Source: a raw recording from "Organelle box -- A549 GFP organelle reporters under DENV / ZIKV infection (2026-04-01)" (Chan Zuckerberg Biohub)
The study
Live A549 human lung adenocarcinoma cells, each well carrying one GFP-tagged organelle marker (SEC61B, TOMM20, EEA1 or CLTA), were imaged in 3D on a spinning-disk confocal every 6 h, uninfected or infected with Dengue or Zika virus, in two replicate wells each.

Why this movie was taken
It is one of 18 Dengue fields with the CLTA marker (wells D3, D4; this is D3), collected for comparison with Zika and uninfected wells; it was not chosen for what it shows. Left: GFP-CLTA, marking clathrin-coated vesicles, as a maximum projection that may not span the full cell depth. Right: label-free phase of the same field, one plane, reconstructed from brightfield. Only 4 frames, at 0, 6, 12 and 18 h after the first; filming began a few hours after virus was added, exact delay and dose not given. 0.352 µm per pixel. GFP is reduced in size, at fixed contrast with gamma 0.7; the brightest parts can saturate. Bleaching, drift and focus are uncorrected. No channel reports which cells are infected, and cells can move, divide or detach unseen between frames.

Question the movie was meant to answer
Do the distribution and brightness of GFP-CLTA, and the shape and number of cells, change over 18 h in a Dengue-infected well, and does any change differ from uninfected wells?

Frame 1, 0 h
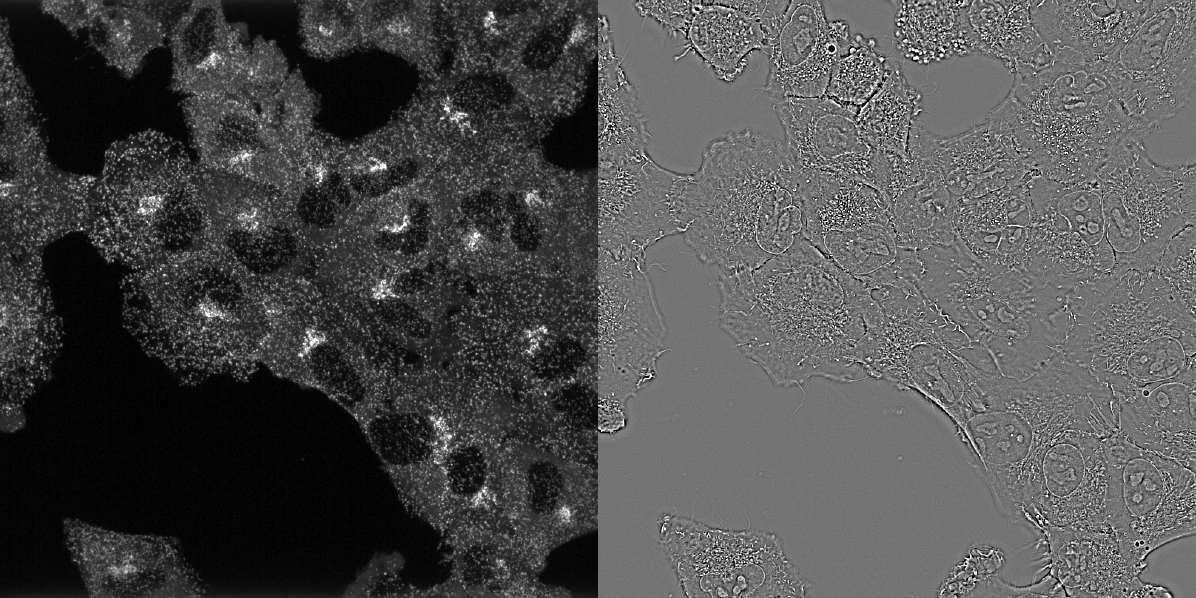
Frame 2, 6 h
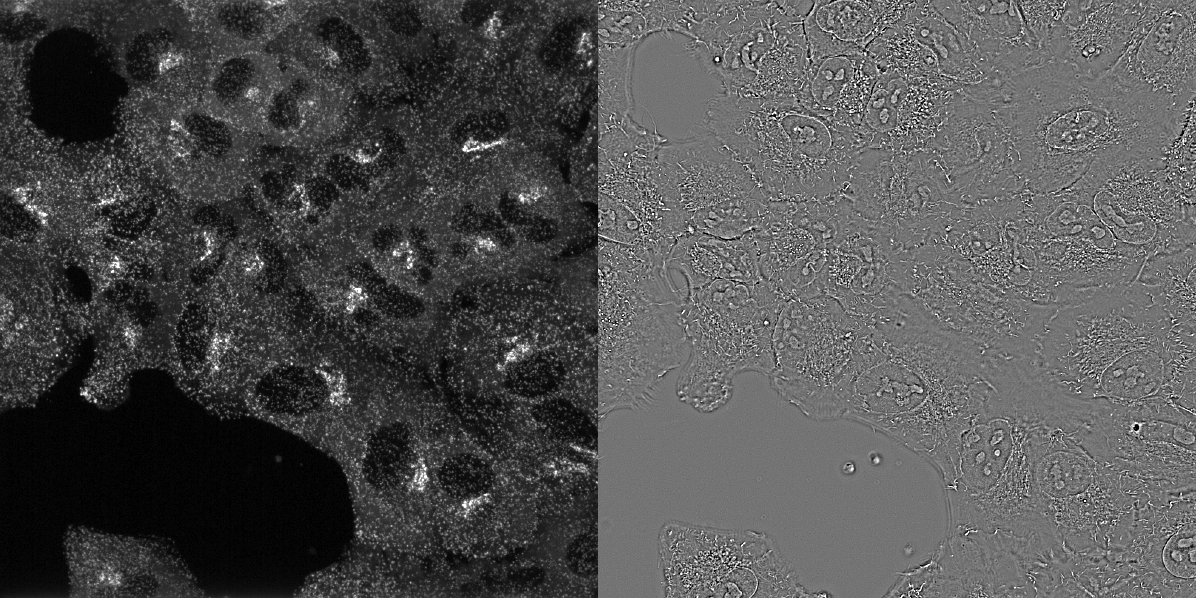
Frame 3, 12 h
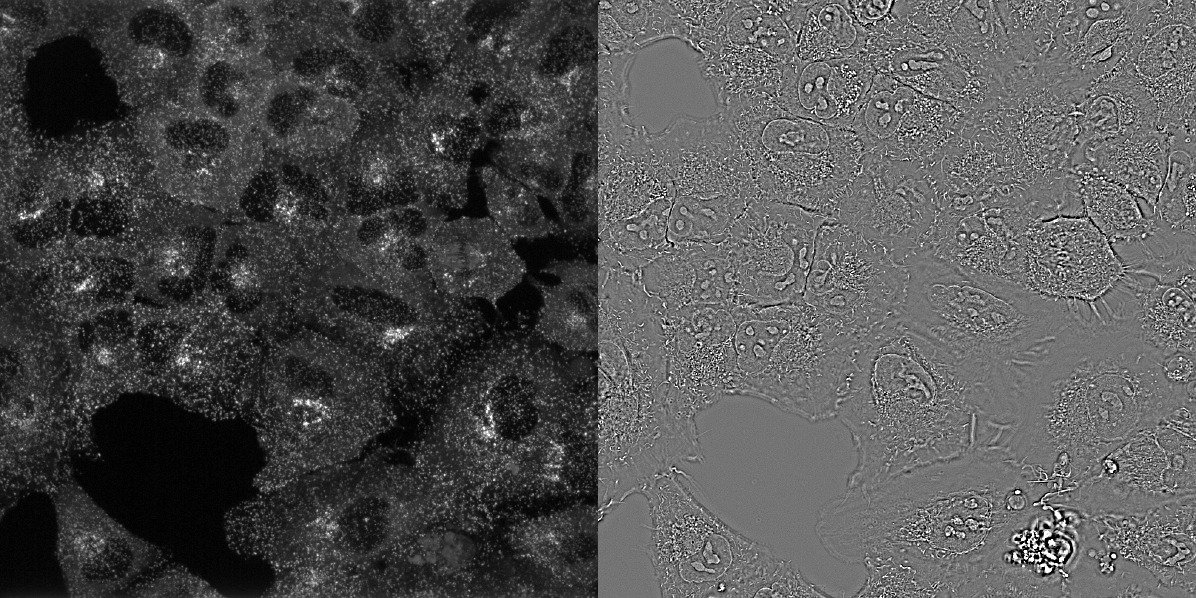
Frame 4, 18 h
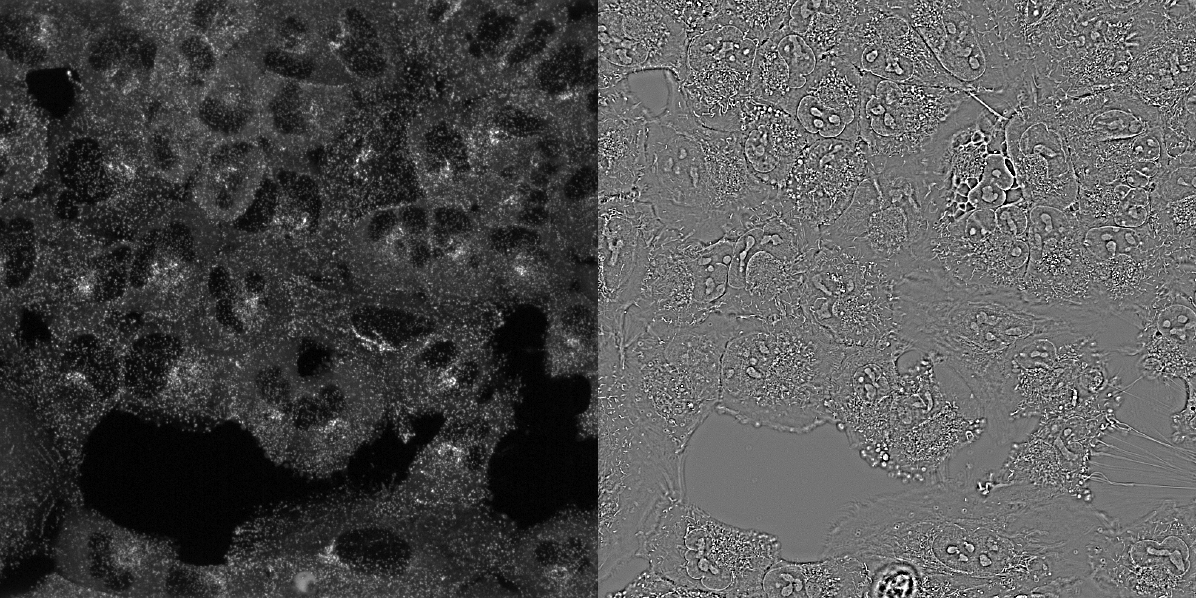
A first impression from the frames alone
One cell becomes packed with large lucent vacuoles while its neighbours stay flat. Seen: at 18 h, sharp-edged lucent compartments a few µm across fill one cell's cytoplasm and press on lobed or paired nuclei. No cell here looked like this at 12 h, and adjacent cells are unaffected, so focus or medium is unlikely to be the cause. Known: Zika can swell the ER into vacuoles before paraptosis-like death. Inference: this may be an infected cell with swollen ER, or one with swollen macropinosomes or endosomes. No obvious bright GFP-CLTA rims outline the vacuoles, so a clathrin-rich origin is not supported, though the projection could hide weak rims. The all-or-none look suggests a threshold or a single infected cell.

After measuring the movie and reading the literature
Bubble-filled cells seen late in dengue wells
At the last time point one lung cell in a dengue-treated well had clear, sharp-walled pockets in it, and one clear case of a bubble-filled cell was seen in each of the two other dengue fields opened but in neither of two uninfected fields; whether these cells were infected, and what the bubbles are, was not tested.

What cannot be tested comes first. No channel marks infected cells, and blind scoring was no longer possible, so "an infected cell" cannot be shown.

What is seen: at 18 h one attached cell has sharp-walled clear compartments, clustered around an island of granular organelles and along its edge. Eighteen dark lumens, median 2.1 µm, take up 14% of its outlined cytoplasm, against 3% in a flat neighbour. They do not fill the cell, and pressure on the nucleus is only an impression. A flat cell without vacuoles held the spot at 12 h, so onset took less than 6 h if it is the same cell.

GFP-CLTA is lower in these lumens (0.68, p=0.005) and not raised at the rims (0.92, within the null). In the vacuolated cells of the two other Dengue fields, however, lumens are not significantly dimmer (p=0.28 and 0.18), and an earlier stronger result for one of them came from a box that reached other cells. A projection can hide both exclusion and weak rims, and I had no positive control for rims. A clathrin-coated source is unsupported, not excluded; uncoated endosomes or swollen ER both fit.

Repeats: each of the two other Dengue fields has one clear vacuolated cell at 18 h and one possible. Neither uninfected field has one in any frame. The one Zika field has no packed cell, only cells with one to several vacuoles. Three of three Dengue against none of two uninfected fields gives p=0.1 at best; two Dengue fields share a well, and the controls are sparser. The other fields' vacuoles are rounder than the main cell's angular pockets, so the three cells may not be one class.

A cleft explanation remains. The single phase plane cannot separate a vacuole from fluid between overlapping cells, and the slot and pocket at the right border lie near a gap seen at 12 h. The 12 lumens left after removing the border structures favour vacuoles.

I commit to real vacuolation (about 75%), an even chance that Dengue exposure is involved, and no firm membrane source. Vacuolation is known in Zika-infected cells and in blood phagocytes with Dengue, where a quarter of mock cells also vacuolate. With no paper for this record, what is left as new is three unproven cells in A549. Blind scoring of all 52 CLTA fields, then SEC61B and EEA1 wells, would decide it.

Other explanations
1) Swollen endosomes, lysosomes or macropinosomes: about 30%. For: rounded clustered lumens near the perinuclear GFP in DENV1_5 and DENV2_8. The lack of CLTA rims does not exclude it, since mature macropinosomes and late endosomes need no clathrin coat.
2) Clefts between or under cells with retraction strands: about 25% for the main cell. For: angular shapes; the slot at (411,165) and pocket at (415,197) lie on the border; a GFP-black gap lay nearby at 12 h; two DENV1_5 cells have large smooth polygonal areas outside a compacted organelle island. Lower GFP in the lumens fits clefts as well as vacuoles. Against: 12 small lumens inside the left margin, and signal well above the cell-free gap, though overlapping cells could supply it.
3) Non-viral stress, crowding or early death: about 45%; not excluded, and compatible with rivals 1 and 2.
4) Lipid droplets: under 5%; droplet-like granules here are bright, not dark.
5) Focus or reconstruction artefact alone: under 5%.
ER swelling, rival 1 and rival 2 compete over the structure; rival 3 and Dengue compete over the cause.

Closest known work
Nearest opened: PMC7508361 (passages): paraptosis-like vacuolation in Zika-infected human myoblasts. Same: vacuolation of infected cells. Differs: Zika, EM at 48 h, infection known. PMC6971992 (passages): review describing ER-derived vacuoles and paraptosis-like death in Zika infection by time-lapse and EM, citing Monel et al. 2017; PMC5470047 (Monel) was tried and is not in the open collection. PMC8121593 (passages): Dengue coculture vacuolates blood mononuclear cells at 24 h, 82.5% vs 24.1% in mock, associated with TNF-α. Same: Dengue. Differs: phagocytes in whole blood; it also shows that mock cells vacuolate. PMC9640912 (passages): perinuclear ER signal rises over 20 h in live Dengue-infected cells; no vacuole passage returned. PMC10754076 (passages): flaviviruses gather ER near the nucleus; no vacuole passage returned. PMC11166935 (search result only). Left as new: only three vacuolated cells in Dengue-exposed A549, without proof of infection.

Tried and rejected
Counting dark lumens as a vacuole score: rejected, it also fires on dead or rounded cells and on texture, including 4 clusters in the Zika field. Box-based GFP exclusion: replaced by outlined cells, after which only the main cell stays significant. "All-or-none, threshold": not upheld; vacuole size and number differ among Dengue cells, and Zika cells carry one to several. Clathrin-rich origin: not supported, but rim sensitivity was not calibrated. Lipid droplets: wrong contrast. Blind scoring: not possible after the fields had been seen.

